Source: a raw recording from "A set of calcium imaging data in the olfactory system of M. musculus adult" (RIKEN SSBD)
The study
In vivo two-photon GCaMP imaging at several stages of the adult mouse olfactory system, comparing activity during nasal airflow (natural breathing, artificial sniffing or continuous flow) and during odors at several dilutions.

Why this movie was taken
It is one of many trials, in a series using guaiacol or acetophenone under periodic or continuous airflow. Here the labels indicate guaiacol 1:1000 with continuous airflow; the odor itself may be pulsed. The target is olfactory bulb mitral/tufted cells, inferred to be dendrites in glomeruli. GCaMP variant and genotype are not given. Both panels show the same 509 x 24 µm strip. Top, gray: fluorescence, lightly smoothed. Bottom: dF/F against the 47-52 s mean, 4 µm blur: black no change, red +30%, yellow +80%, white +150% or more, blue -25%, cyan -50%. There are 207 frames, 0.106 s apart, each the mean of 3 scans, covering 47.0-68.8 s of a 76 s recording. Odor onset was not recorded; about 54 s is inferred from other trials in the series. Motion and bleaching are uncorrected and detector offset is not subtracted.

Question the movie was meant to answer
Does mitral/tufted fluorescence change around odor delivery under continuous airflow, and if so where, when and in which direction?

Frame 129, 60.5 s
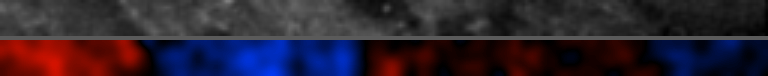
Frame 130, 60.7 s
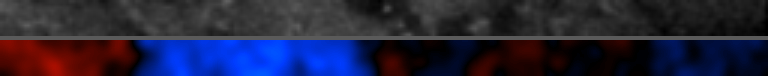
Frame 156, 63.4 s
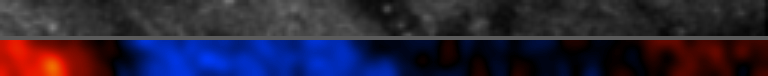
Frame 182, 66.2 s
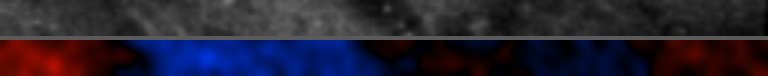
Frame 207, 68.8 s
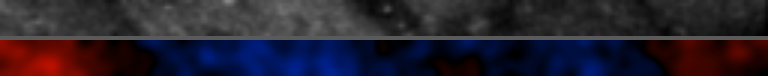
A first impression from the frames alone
About eight seconds of suppression after a train of strong excitation. The frames show mitral/tufted calcium falling smoothly from a burst through baseline to about 33% below rest near 61.1 s. It then recovers over many seconds and is still 5-10% low at the end. The drop fills one territory while the neighbour stays raised, and the notes report the same course in a repeat trial, so drift or dimming of the whole field is unlikely. Established: GCaMP decay and fast synaptic inhibition are too brief to explain it, and a negative signal needs resting activity to remove. Inference: GABA-B inhibition, reduced sensory release or afterhyperpolarization could silence these cells after odor offset, perhaps marking the end of the odor or resetting gain.

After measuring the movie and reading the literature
After an odor, its glomerulus goes quiet
In 6 of 6 recordings from one patch of mouse smell-relay tissue, the glomerulus most strongly resting-bright dropped to about half its resting brightness within about a second of the last odor pulse and recovered over roughly one to several seconds, depending on the odor and airflow.

What cannot be tested comes first. These movies include no odor-free trial, drug, input imaging or stimulus record, so the cause is inferred throughout. All six trials come from one strip of one field.

The drop itself is seen in 6 of 6 trials. In this movie the bright glomerulus follows ten odor pulses with rises up to +207%, then crosses baseline about 0.4 s after the last peak and reaches -50% at 61.1 s, against a baseline SD of 3.7%. The first reader underestimated the depth (-33%). Half is back after 3 s and -11% remains at the end. Part of that remnant may be drift, since this glomerulus was declining slightly before odor; in one acetophenone trial drift would explain nearly all of it.

It is not optical. Every pixel in the glomerulus falls, the image moves 0.15 px or less, no frames repeat, and the left neighbour is +40% at the time. Three-scan averaging and smoothing cannot make opposite changes in neighbours. Dimming by activity poorly fits the deep phase, because late pulses still reach 89% of the first pulse's fluorescence.

"Eight seconds" does not generalize. Half-recovery is 2.5-3.0 s for guaiacol and 0.7-1.0 s for acetophenone in continuous flow, with no tail here for acetophenone in periodic flow. The mid glomerulus dips more after the odor that drives it more, but the left glomerulus is driven without undershoot, and the bright one drops equally deeply after the odor that drives it less.

In periodic trial 151, airflow-locked modulation of the bright glomerulus falls from 0.32 to 0.10 and returns to 0.29 about 2.5 s after offset, while the right glomerulus keeps its own, so air was still pulsing. In trial 147 only one cycle is flattened. The left glomerulus also loses modulation, for longer, while raised. Losing airflow following is therefore not specific to the glomerulus that drops.

The best reading is loss of ongoing activity after offset. Sensory adaptation, inhibition within the glomerulus and intrinsic hyperpolarization would look alike, and lateral inhibition is not excluded. GABA-B and a role in marking odor end are untested ideas.

The phenomenon is known. PMC13066794 reports persistent, inverted post-odor responses in mouse mitral/tufted glomerular dendrites, including inhibition, mechanism unresolved. Basal activity partly driven by airflow supplies the signal to lose. The probable source paper could not be read. What may remain new is the altered airflow following, on two trials in one field.

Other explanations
1. Bleaching, drift, focus or averaging: under 3% for the deep phase. For the last 5-10%, slow baseline drift is a real possibility.

2. Activity-driven dimming of the indicator (acidification, blood absorption): under 5% for the deep phase. Pulse peaks fall only from 3.07 to 2.73 times baseline across the train, about 11% dimming if evoked calcium was constant, which is an assumption. The slow tail could be partly this, about 15%. No reference dye to test it.

3. Airflow mode changing at odor offset: about 5% for the deep phase, which is also present in 2 of 2 periodic trials with right still airflow-modulated. It could shape the tail in continuous trials.

4. Elevated 47-52 s baseline (airflow-driven tonic activity, so the drop is a return to a silent floor): not really a rival but a compatible reading. The floor, 0.125 in 149, is near the resting level of mid and right (0.10-0.11).

5. Lateral inhibition from neighbours still active: about 10%. Left stays up after guaiacol, and far stays up after acetophenone (+0.4 to +0.5 at 61-62 s), so I cannot exclude it. Bright does also undershoot in 146 with left near zero.

6. Peripheral adaptation, GABA-B and afterhyperpolarization: not separable. PMC4585128 favours the periphery over minutes. PMC3166066 goes against pure loss of sensory drive. PMC13116878 found that blocking sensory neurons lowers basal glomerular calcium.

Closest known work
Nearest: PMC13066794 (opened by search words). Two-photon GCaMP6f imaging of mouse mitral/tufted dendrites in glomeruli, 5 s odors including acetophenone. OFF responses are anticorrelated with ON responses and persist for seconds; it discusses ON excitation turning to OFF inhibition and leaves the mechanism open. Same: cell type, compartment, sign and timescale. Differs: population vectors; the passages read do not separate airflow-locked activity from offset. Left as possibly new: only the change in airflow-locked modulation after odor.

PMC8059884 (opened): mitral/tufted suppression nearly always comes with reduced glutamate input; it scores suppression from onset to 0.5 s after offset.

PMC4585128 (opened): habituation after 30 s odor, attributed to the periphery; minutes, and measured on later odor responses.

PMC13116878 (opened): basal glomerular calcium depends partly on sensory and airflow-evoked spiking; not about odor offset.

PMC3166066 (opened): spontaneous bulb firing not driven mainly by receptor neurons.

PMC6597857 (opened): detecting suppression with GCaMP6f depends on baseline activity.

PMC3578271 (opened): juxtaglomerular OFF cells.

Patterson 2013 odor afterimage (PMC3761593): could not be opened; known only through citations.

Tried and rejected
- Single-exponential recovery: needs a floor of -8 to -17% in the four continuous trials and 151, and tau varies from 0.6 to 3.2 s, so bin means and half-times were used.
- Reduced spontaneous fluctuation as a sign of silence: frame-to-frame differences were the same before and late after odor in 149 (0.038, 0.037), so it gives no support. The 61-63 s high-pass value is dominated by the recovery slope.
- Undershoot as a simple function of excitation: rejected as a general rule.
- "Only the undershooting glomerulus loses airflow following": rejected, left loses it too.
- One script failed on a format error and was rerun (then 25).

